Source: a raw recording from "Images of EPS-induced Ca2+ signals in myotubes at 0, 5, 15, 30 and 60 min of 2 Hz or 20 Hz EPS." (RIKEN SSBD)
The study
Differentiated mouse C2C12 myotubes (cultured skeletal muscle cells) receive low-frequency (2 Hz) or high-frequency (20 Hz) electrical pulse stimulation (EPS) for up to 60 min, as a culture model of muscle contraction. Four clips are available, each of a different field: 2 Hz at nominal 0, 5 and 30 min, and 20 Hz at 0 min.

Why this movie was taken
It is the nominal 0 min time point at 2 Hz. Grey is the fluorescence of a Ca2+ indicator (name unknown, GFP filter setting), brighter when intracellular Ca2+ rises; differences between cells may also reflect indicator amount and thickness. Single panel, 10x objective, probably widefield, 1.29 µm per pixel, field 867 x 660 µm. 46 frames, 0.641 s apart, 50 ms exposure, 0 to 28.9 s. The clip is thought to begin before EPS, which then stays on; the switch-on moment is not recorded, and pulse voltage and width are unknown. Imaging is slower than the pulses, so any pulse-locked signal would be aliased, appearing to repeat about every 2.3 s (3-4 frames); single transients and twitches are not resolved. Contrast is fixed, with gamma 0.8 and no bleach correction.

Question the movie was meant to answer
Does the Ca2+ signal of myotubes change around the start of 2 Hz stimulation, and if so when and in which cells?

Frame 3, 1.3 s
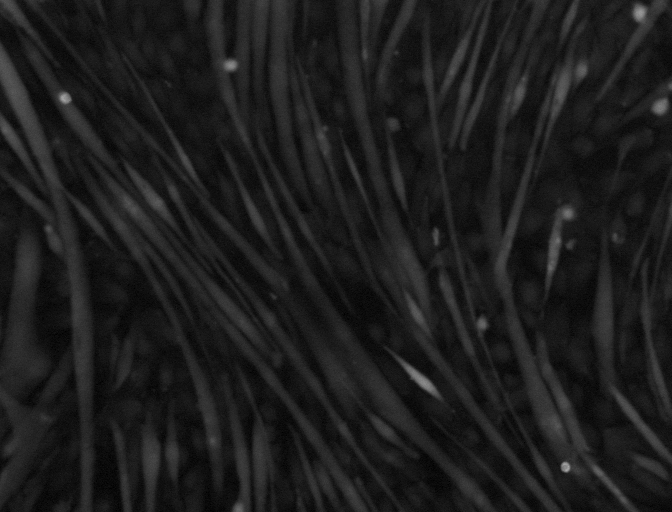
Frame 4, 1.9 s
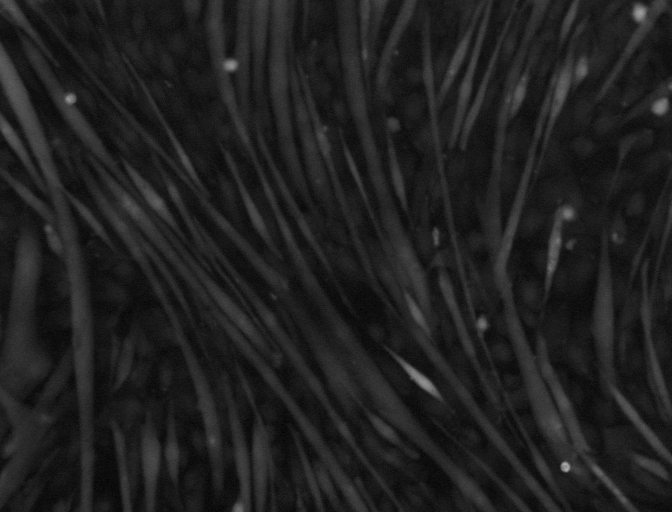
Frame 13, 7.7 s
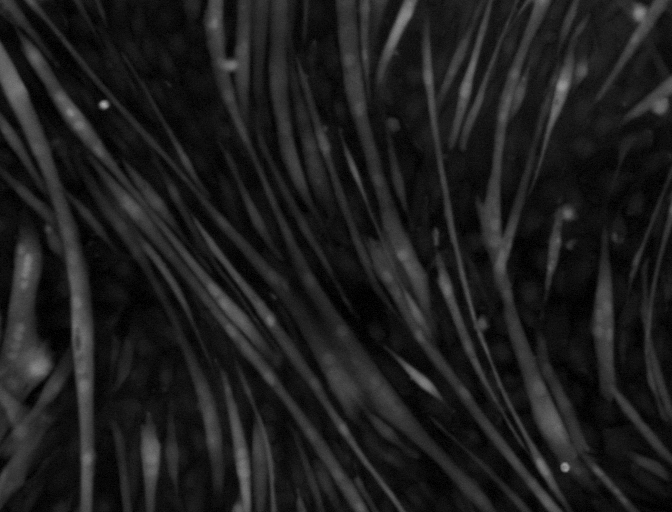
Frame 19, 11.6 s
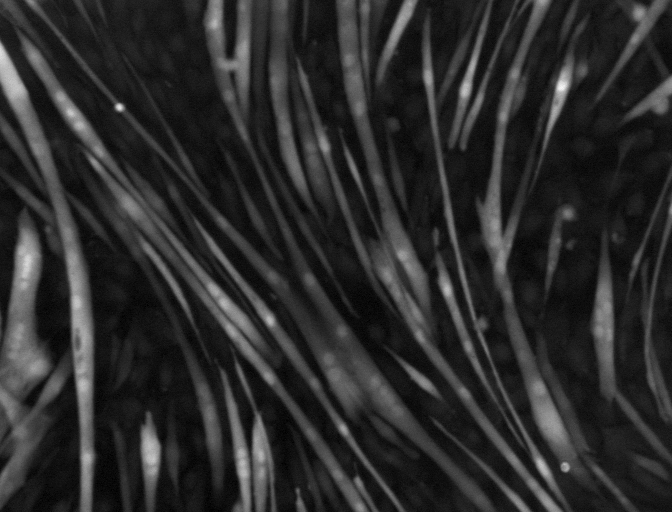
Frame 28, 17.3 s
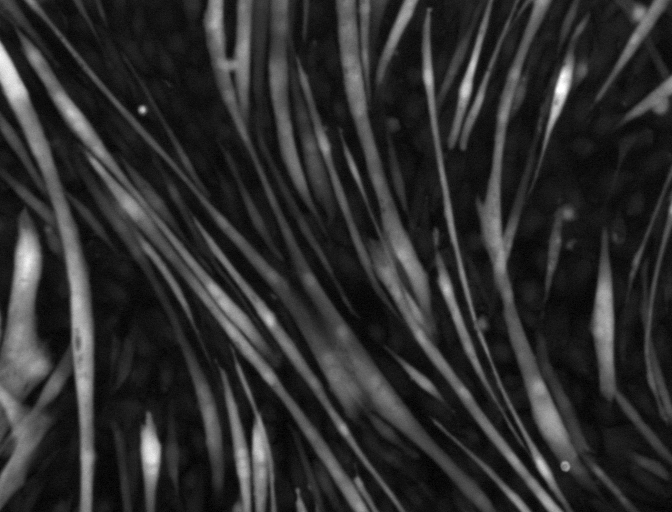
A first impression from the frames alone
Ca2+ enters the myotube tip in segments, apparently too fast for buffered diffusion alone. Seen: at 7.7 s the body of the myotube brightens with a sharp limit. The next segment toward the tip brightens by 8.3 s, and the segment beyond it at about 9.6-10.9 s. The end then stays raised with little swing. A rough kymograph reading is several tens of micrometres (about 30-50) in about 3 s. Known: diffusion distance grows with the square root of time, and buffered cytosolic Ca2+ diffuses slowly. Inference: this spread suggests a regenerative step such as slow Ca2+-induced release, segment-by-segment recruitment by successive pulses, or a separate cell joined at the end. The notes proposed passive filling, which this timing makes less comfortable.

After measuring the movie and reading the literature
Myotube tip lights up late, all at once
When 2 Hz electrical pulses begin, the far end of one cultured muscle cell brightens about 2.5 seconds after the rest, rising nearly all together rather than as a moving calcium front, which a separate slow cell or a slow end region would explain but which these images cannot tell apart.

At the start of 2 Hz stimulation most myotubes in this field brighten together. One broad myotube at the left edge has a late upper end. The lateness is real in this one tip: the body jumps at frames 13-14 (7.7-8.3 s), while the end climbs until frame 20-21 and then holds a plateau with about five times less relative swing. Drift, compression blocks, saturation and general background do not produce it.

The reported march toward the tip is not supported. The display contributed to it: the sampled line runs along a row of bright nuclei whose ends look like fronts, and a camera-offset step lifts the faint outermost pixels at frame 16. With background removed, levels over some 31 um reach half-plateau at nearly the same frame. A common ramp fits better than fronts of 5-50 um/s, and injected fronts of 10 and 20 um/s are recovered by the same test.

The first reader was right to doubt passive filling: diffusion fits about 1.7 times or more worse than the common ramp, even with uptake and indicator saturation. But the regenerative front proposed instead is disfavoured too. The reader's third option, a separate cell at the end, fits better. A spindle-shaped slow component about 70 um long overlaps the end of the myotube, though a slow domain inside the same cell would look identical.

Several results count against a perfectly unitary tip. Its outer rows lead slightly, a slightly reversed front fits marginally better, and the common ramp stays above the error a correct model reaches. The overlap zone also gives an early response that is unexplained. Distant patches resemble the tip in shape, but only one of four shares its timing.

Late patches occur in both movies that contain an onset. A common rise is best or tied in 12 of 13, yet the comparison excludes 10 um/s clearly in only 5 and 20 um/s in only 2; one patch leans toward a front. The clearest is a 20 Hz patch of about 3700 um2 that waits four frames and then switches on as a unit. The claim is therefore limited to this tip, with a few similar patches.

No paper was found for the dataset. The nearest opened result shows that local Ca2+ in C2C12 myotubes stays within about 20 um while depolarisation activates the cell in under 25 ms. Cause and cell border are untested; a membrane label and imaging at 50-100 Hz would decide.

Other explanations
Passive filling by diffusion from the body, about 12%. FOR: smooth, low-swing tip, as a low-pass region would be; the pulses are undersampled. AGAINST: best fits at D up to 100 um2/s, with free body light and uptake, have rms 0.093; allowing indicator saturation of 0.5-0.95 gives 0.095-0.110; the best of any is 0.088, needing D 400 um2/s and 0.95 saturation. Common ramp 0.051. LIMIT: one-dimensional, uniform width and simple uptake; a tapering width was tried only in a check, where it also asked for about 600 um2/s.
Regenerative front from the body (e.g. Ca2+-induced release), about 5%. FOR: lateness alone. AGAINST: 5-20 um/s fits at 0.157-0.079 and injected fronts of 10 and 20 um/s are recovered. A front above about 50 um/s inside the tip cannot be told from a common rise, but would need a separate 2.5 s wait.
Successive pulses recruiting several segments in order, about 5%: no order toward the tip; the slight order is the reverse. One domain building up over pulses is included in the best explanation.
Artefact only, under 3%: see artefact checks.

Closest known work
Nearest, PMC5593883 (passages opened): in C2C12 myotubes uncaged Ca2+ stays within about 20 um, while light-evoked depolarisation reaches the whole cell in under 25 ms; with cadmium the rise stays local. Same: Ca2+ itself spreads little, electrical spread is fast. Differs: optogenetic, fast confocal. Left as new: an end that rises seconds late as a unit under pulse trains, if it is part of the same cell.
PMC3534077 (passages opened): C2C12 at 1 Hz with Fluo-8; pulse-synchronised Ca2+, about 80% of myotubes contract. Unequal responders are thus known; no sub-cellular timing in the passages read.
PMC11550887 (passages opened): review of Ca2+ buffering and diffusion; background only.
PMC7870689 (not opened, abstract): slow Ca2+ transient through ATP/IP3 after low-frequency stimulation of adult fibres; a possible mechanism, no spatial result in the abstract.

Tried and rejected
Reading the kymograph limits as Ca2+ fronts: those at y about 244 and 288 are the ends of a row of brighter nuclei on the sampled line. Using the outermost pixels: they sit at background level and jump with a camera-offset step between frames 15 and 16. Reading the edge in the half-rise map (y about 243) as a membrane: threshold crossing of a mixed trace makes such a jump. First diffusion fits hit the D limit; a check crashed. Near/far half-rise times in small patches gave mixed trends, some with the far part later by 0.7 s to several seconds; repeated with a body-light term in a check.

